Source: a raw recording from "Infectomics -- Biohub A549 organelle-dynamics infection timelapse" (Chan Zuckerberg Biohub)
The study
The archive films live A549 human lung adenocarcinoma cells carrying fluorescent reporters, uninfected or infected with a flavivirus, in 3D over time on Mantis, a combined label-free and light-sheet microscope. With this marker there are 45 dengue fields (five wells) and 9 uninfected fields (one well). Fields of one well can overlap, so they are not independent replicates.

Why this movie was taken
It is one field of well A4, dengue virus at MOI 5, and was not chosen for what it shows. Left panel: light-sheet fluorescence, green = SEC61B (endoplasmic reticulum), magenta = pAL40 (viral infection reporter). From general knowledge, not the record, such sensors are anchored in the endoplasmic reticulum and move into the nucleus when cut by the viral protease. Right panel: label-free phase of the same field, one plane. 67 frames, 30 min apart, from 3 h to 36 h after infection (taking the archive's 'hours post perturbation' as the first frame); 0.227 µm per pixel. The fluorescence is a projection that may not span the cells' whole depth, shown with gamma 0.7 and fixed contrast; the brightest parts can saturate. Bleaching, drift and focus are not corrected.

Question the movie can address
Do the reporter's location, the endoplasmic reticulum and the cells' shape and number change over this period, and if so when and in which cells?

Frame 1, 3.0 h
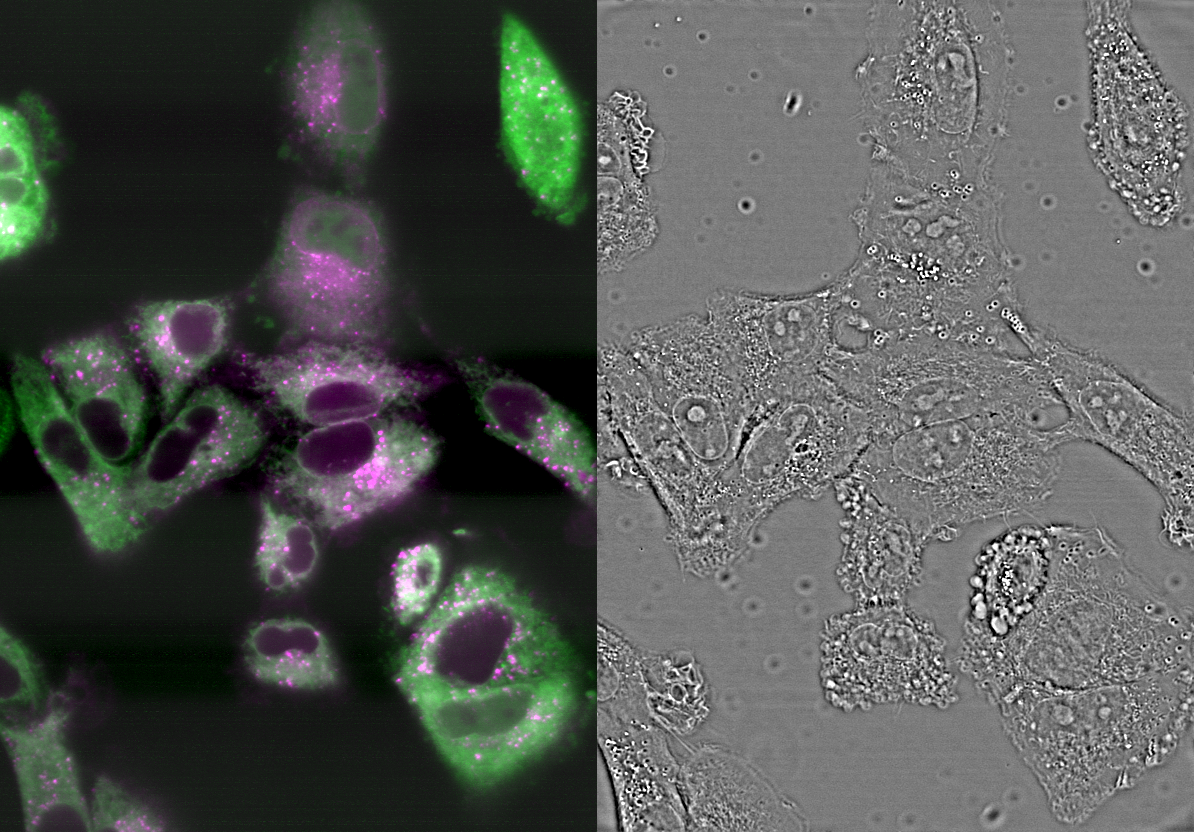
These A549 lung carcinoma cells are hosts for a virus that depends on their endoplasmic reticulum (ER). SEC61B, a subunit of the translocon that passes new proteins into the ER, marks that membrane. Dengue RNA is translated there into one polyprotein, which host proteases and the viral NS2B-NS3 protease cut, and the virus then remodels the membrane for replication. If pAL40 works like similar sensors, the protease should release it from the ER into the nucleus, so the movie can test when, and in which cells, that happens.

At 3 h most cells look as expected before much protease has built up. SEC61B forms a lacy network continuous with the nuclear envelope, and pAL40 lies mainly in the cytoplasm around nuclei that hold only a faint signal, which may be out-of-focus haze or a little free reporter. The bright pAL40 puncta, often clustered beside the nucleus, are probably reporter in lysosomes or aggregates; nothing here identifies them as viral.

Cells differ widely in SEC61B level, so each needs to be compared with itself later. Most are spread, with clear nucleoli in phase, but one small cell is already compact and ringed with blebs or vesicles. That stress is probably too early to blame on viral replication.

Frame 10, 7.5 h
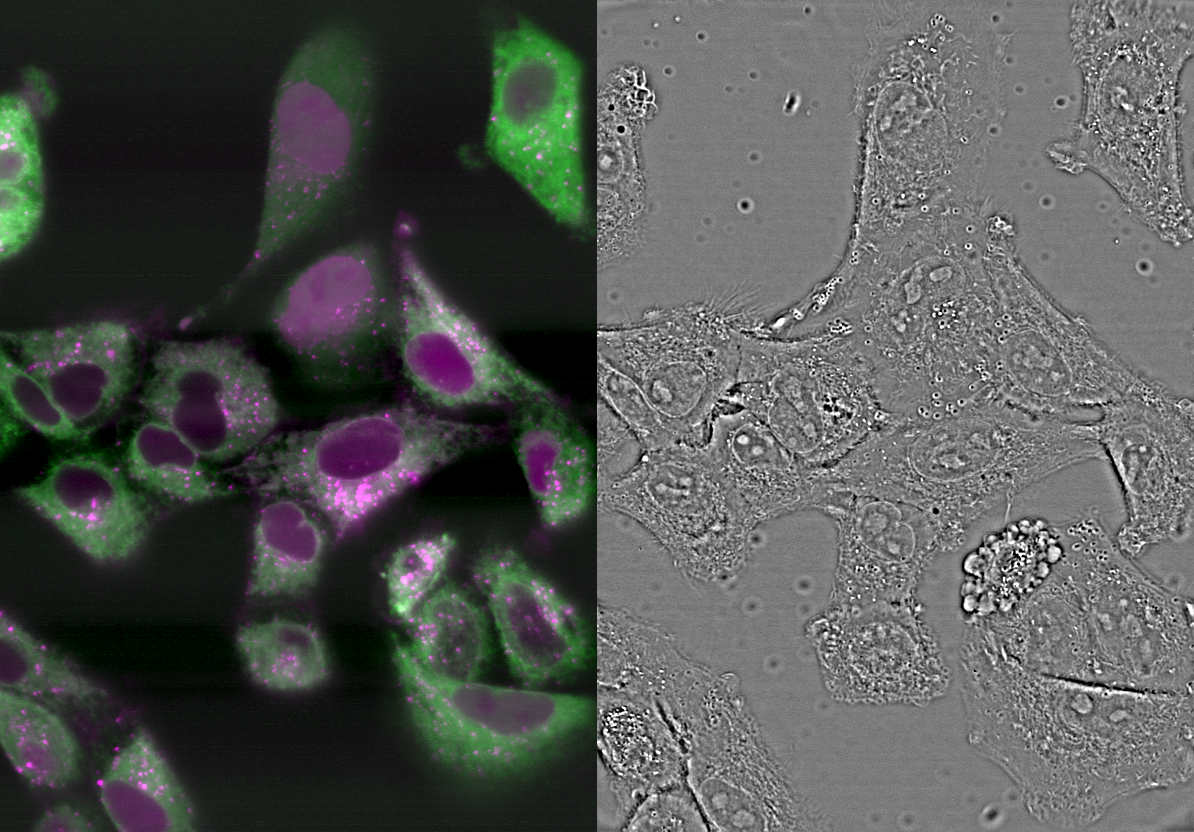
In a minority of cells, pAL40 is beginning to move from the cytoplasm into the nucleus, the change expected if viral protease is cutting it. It is clearest in the two dim cells at the top of the field. Their nuclei start to fill around 6 h, and by 7.5 h they are brighter than the cytoplasm while the juxtanuclear pool has shrunk, so this looks like relocation rather than brighter expression. The migrating cell that left the central pair and its neighbour at the edge show a weaker nuclear rise, with more reporter left outside. Most other nuclei remain dim, so onset is asynchronous. A similar ER-anchored dengue reporter starts to enter nuclei near 8 h (PMC9640912), so this is slightly early; changes in cell height or focus could contribute, and persistence matters.

The ER network is otherwise intact, and responding cells stay spread. The population still proliferates: the large cell beside the blebbed one rounds at 4 h and is two daughters by 4.5 h, and a left-hand cell rounds at 5 h and is two daughters by 5.5 h. Neither division is followed by marked nuclear filling. The blebbed cell persists.

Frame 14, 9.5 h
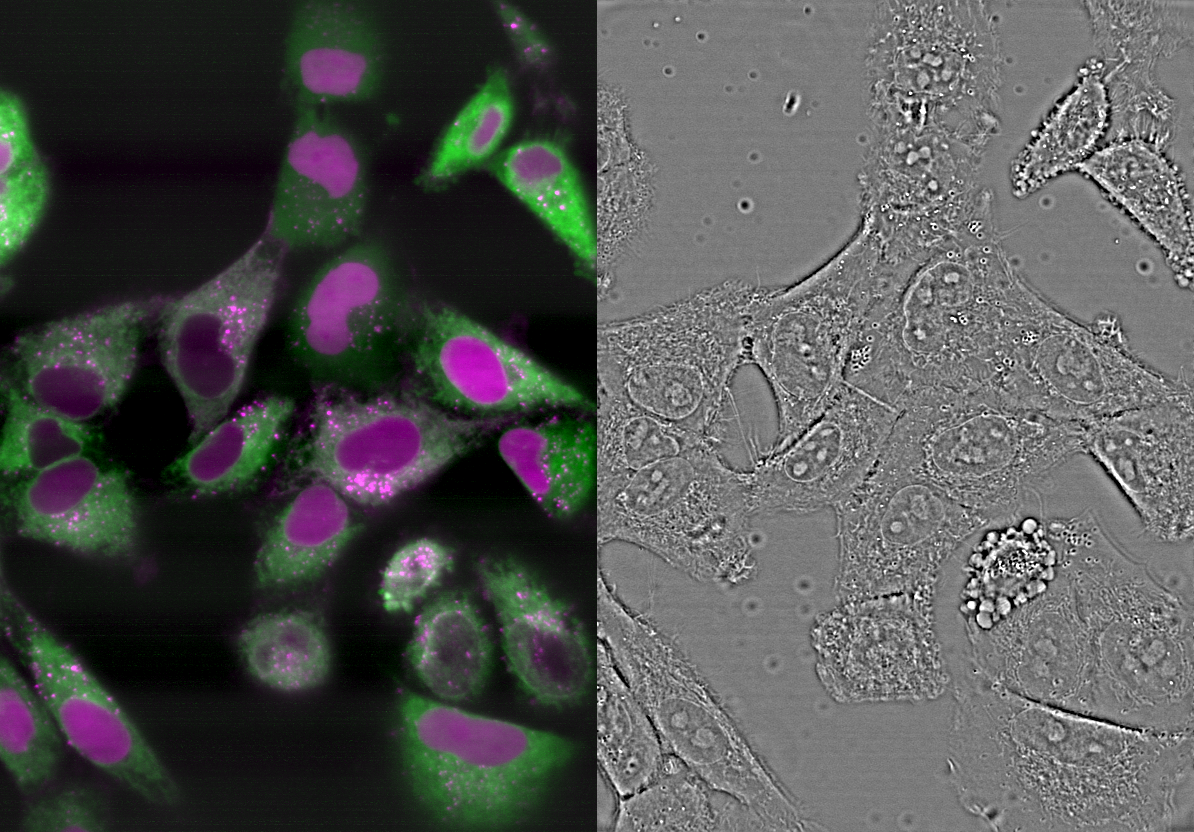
PAL40 release has spread from a few cells to most of the field, as expected if more cells now hold active viral protease. In the migrating cell and its edge neighbour, nuclei brighten steadily. In the migrating cell the ER also loses pAL40 while keeping SEC61B, which argues for relocation over focus. The central cell, the small one below it and the lower-left pair follow more weakly.

Division provides a natural test. The upper dim cell, already nuclear-positive, divides by 8.5 h. Its reporter spreads through both rounded daughters, then concentrates in their nuclei by 9 h, as a soluble, import-competent fragment should once envelopes re-form. The bright SEC61B cell divides by 9 h, and its daughters show moderate nuclear signal at 9.5 h. Mitosis alone does not explain filling: undivided cells fill, while the 4.5 h daughters beside the blebbed cell remain dim.

The cell with the bilobed nucleus also stays dim; its vacuoles at 8.5 h, possibly macropinosomes, soon vanish. ER and spreading are otherwise preserved. In fields of the uninfected well, nuclei stay at about half the reporter level of the cytoplasm over the same hours. That ties the filling to virus exposure rather than to time or illumination, although only one well was left uninfected.

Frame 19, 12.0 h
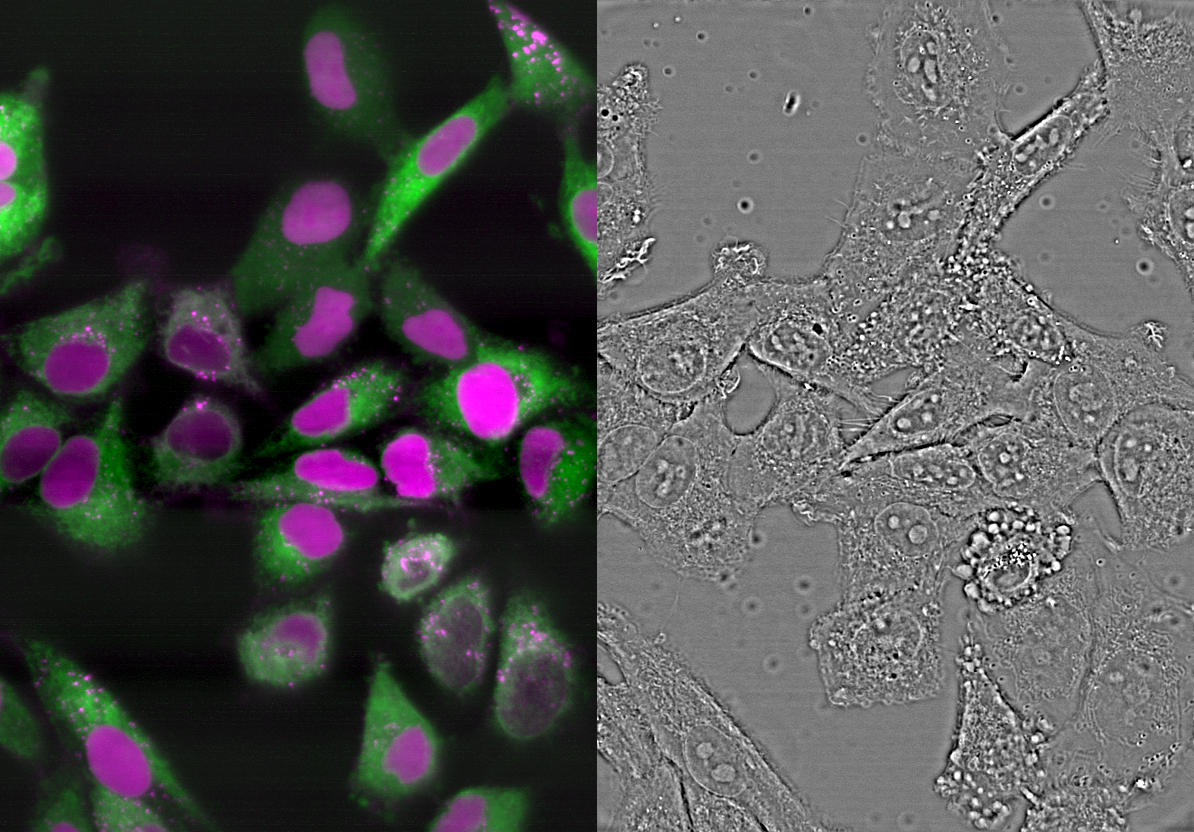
Four mitoses now sharpen the test: reporter that was nuclear before division returns to nuclei afterwards, while largely uncut reporter does not. The dim central cell, the neighbour with clustered puncta and the large bottom cell each release pAL40 through the whole cell at nuclear envelope breakdown (11 to 11.5 h). Their daughters' nuclei refill by 12 h, within one or two frames, consistent with importing a soluble fragment. The cell with the bilobed nucleus, still mostly dim, divides at 11 h, yet its daughters keep most pAL40 outside. Passing through mitosis is therefore not enough to fill a nucleus.

Release also deepens in undivided cells. The migrating cell's nucleus brightens further, the left-hand cluster's nuclei rise as SEC61B comes to dominate their ER, and the square lower cell begins filling around 11 h. The 4.5 h daughters remain dim, perhaps from later infection or less protease. Blebs on new daughters subside in the central pair, fitting mitotic exit. Cells still divide and spread with no clear ER collapse.

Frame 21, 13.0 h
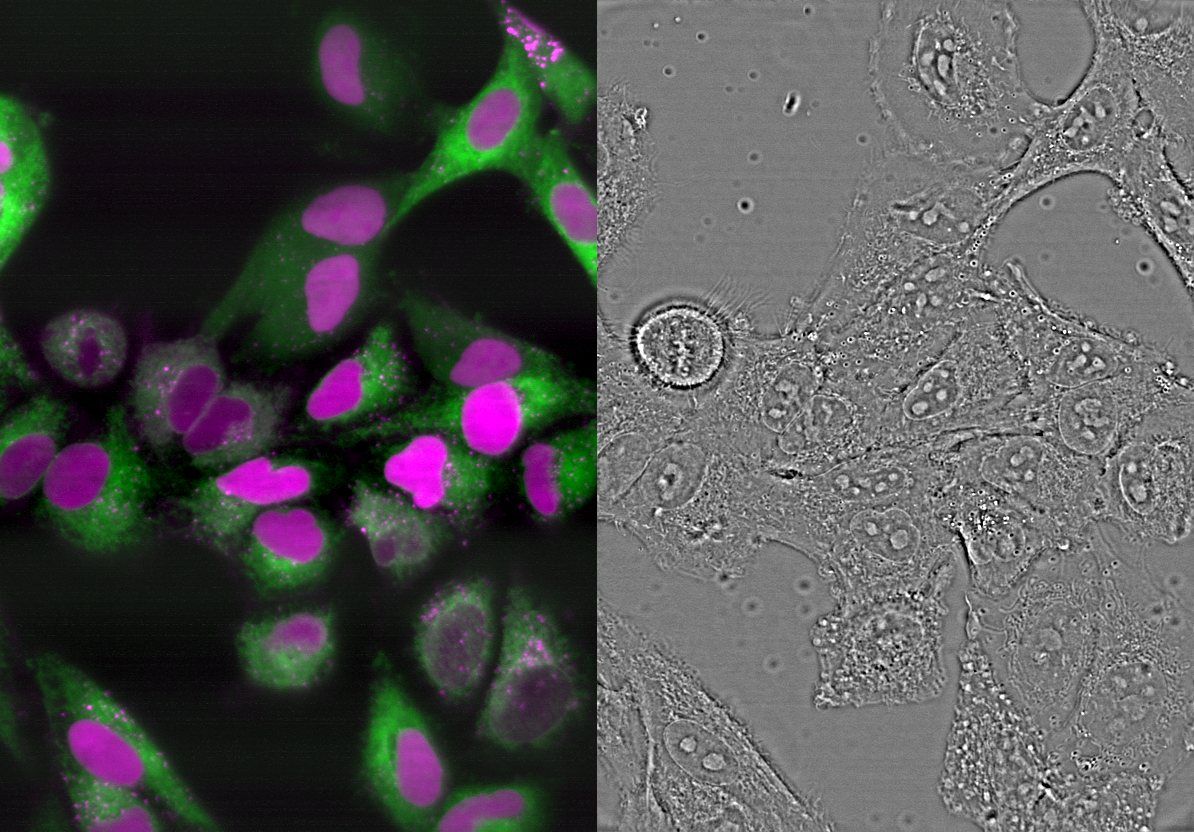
The strongest new evidence against early cell death comes from the cell that has been compact and blebbed since 3 h. It loses its bleb ring by 12.5 h and flattens among its neighbours by 13 h, with clear membrane-free nuclear profiles, perhaps two or one lobed nucleus. Its pAL40 remains mostly outside them. My early reading of stress was therefore at least incomplete: this cell recovered and re-adhered, possibly after slow attachment, and shows little sign of protease activity.

The left-hand cell with a partly filled nucleus rounds up and aligns its chromosomes in a metaphase plate at 13 h. SEC61B membranes are excluded from the plate, and its formerly nuclear pAL40 is no longer concentrated as before. Refilling of its daughters would again test for soluble fragment.

Refilled nuclei in the centre hold their reporter, although two become more notched, probably through post-mitotic reshaping. The bilobed cell's daughters come together with at most a slight nuclear rise; the 4.5 h daughters stay dim. The ER remains intact elsewhere.

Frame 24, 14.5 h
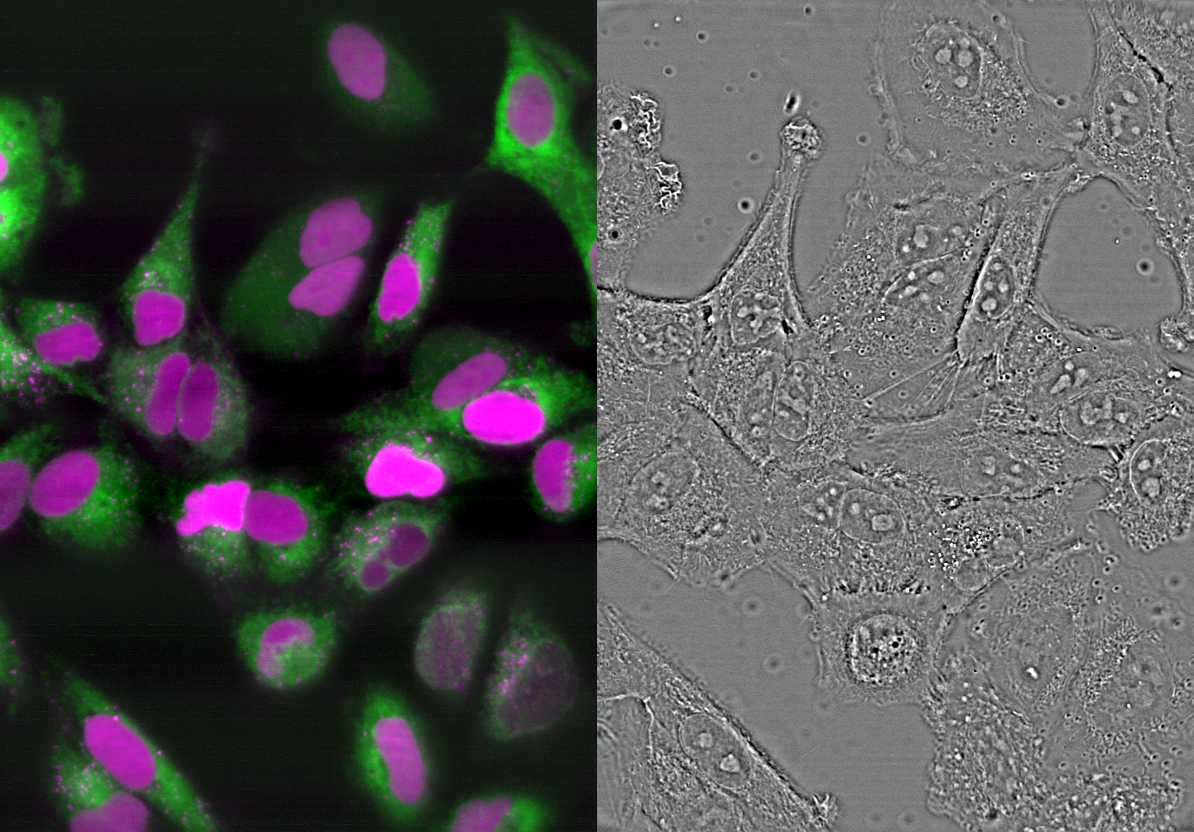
The left-hand metaphase cell provides the predicted result: it divides by 13.5 h and both daughters concentrate pAL40 in their compact new nuclei at once, as soluble, import-competent fragment should. They respread by 14 h, and one then extends a long process tipped by a ruffled or blebbed end, so its motility machinery still works.

Release now reaches late responders. The bilobed cell's daughters fill gradually while undivided, as their ER loses pAL40 relative to SEC61B, so I would now count them as responding. The recovered blebbed cell follows more weakly, its two unequal nuclear profiles brightening as SEC61B comes to dominate outside. Later infection or slower protease accumulation could explain both. The 4.5 h daughters still keep much reporter outside dim nuclei.

A narrow, reporter-positive cell that began in the left-hand cluster, and has not divided during the movie, elongates and migrates out of the centre, leaving retraction fibres. Nuclear filling there needed no mitosis, and motility persists. The square lower cell rounds around a granular nucleus, perhaps approaching mitosis, but its patchy nuclear pAL40 has not yet dispersed. I see no cell death or ER collapse.

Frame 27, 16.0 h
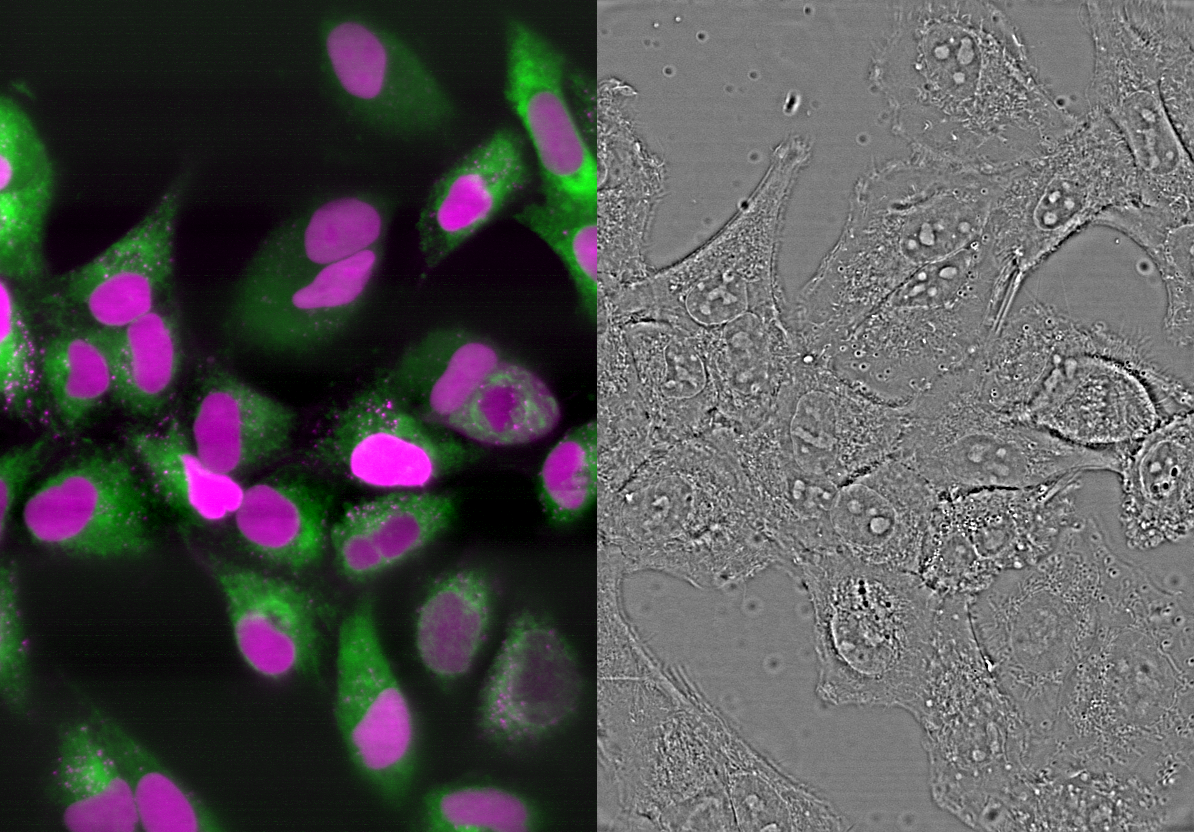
The reporter-bright cell on the right of the central cluster, the same cell that migrated out of the central pair by 7.5 h and filled early, gives the sharpest change, probably by entering mitosis. Its nucleus is intensely filled through 15.5 h. By 16 h the cell is rounded and refractile, pAL40 has spread through it, and SEC61B membranes surround an irregular zone they do not enter, probably chromosomes. Envelope breakdown would free soluble reporter this way within one frame. Nuclear rupture is possible, so refilling in two daughters is the test.

Release deepens among late responders. The bilobed cell's daughters separate as their nuclei brighten, and the recovered blebbed cell's unequal nuclear profiles fill further while its body contracts. One 4.5 h daughter now shows a modest nuclear rise, but its sister stays dim, so siblings can differ in timing.

The square lower cell respreads undivided with a more evenly filled nucleus, so my suggestion of approaching mitosis was wrong. Blebs at the left edge subside, the narrow cell from the left-hand cluster reaches the upper-right cells, and the ER shows no general collapse.

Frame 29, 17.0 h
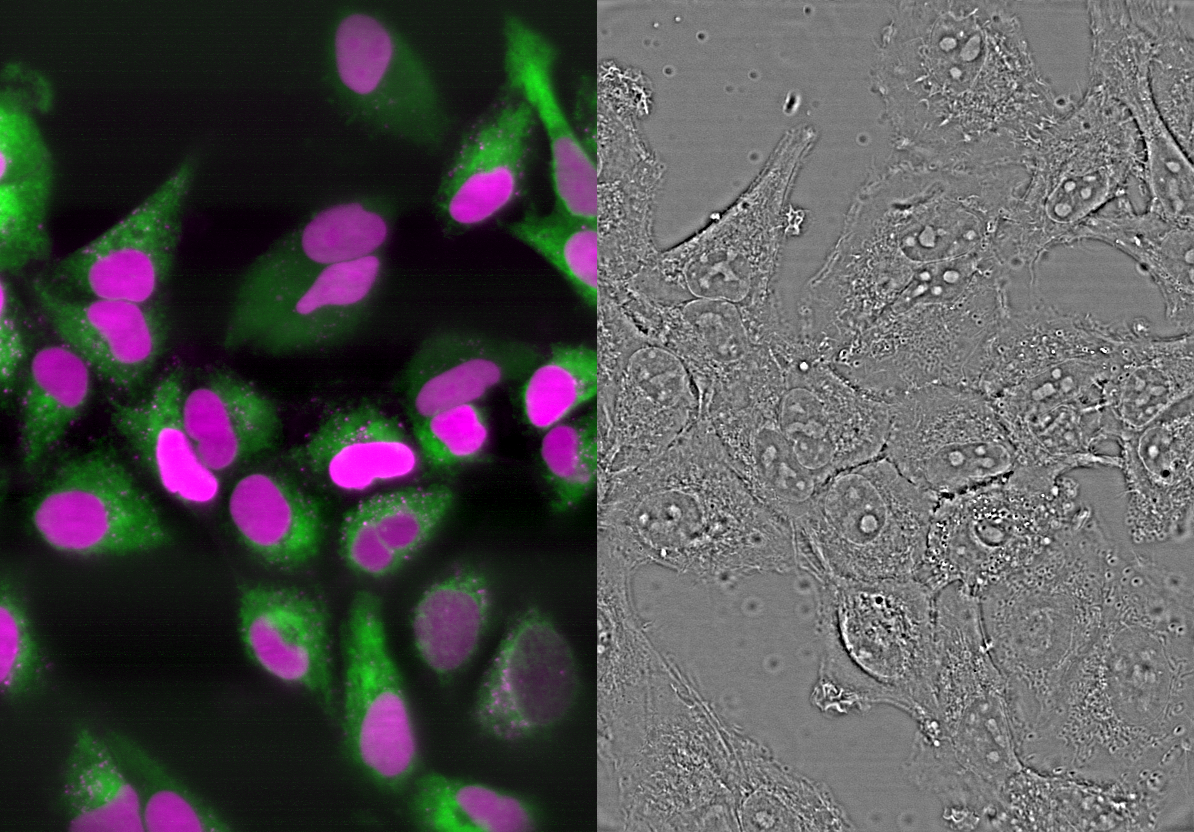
The right-hand cell of the central cluster passes the refilling test: its reporter was dispersed by mitosis, not by nuclear rupture. By 16.5 h it has become two daughters with pAL40 already concentrated in both nuclei, one still hazy. By 17 h both nuclei are intensely filled, and phase shows the daughters flattening beside their neighbours. Import of the soluble fragment was therefore nearly restored within one frame, and a cell with strong reporter release could still complete division.

The square lower cell now looks different from the rest. Its nucleus becomes crescent-shaped around a SEC61B-rich zone while its margin retracts to a stalk with a blebbing tip. This could be early viral rearrangement of perinuclear ER, but ordinary retraction or a crowded centrosomal region could also dent a nucleus, so persistence matters.

The narrow cell that migrated from the left-hand cluster withdraws its trailing fibres and respreads. Blebs or ruffles return at the left edge. The 4.5 h daughters remain unequal, one modestly filled and the other dim. The ER shows no general collapse.

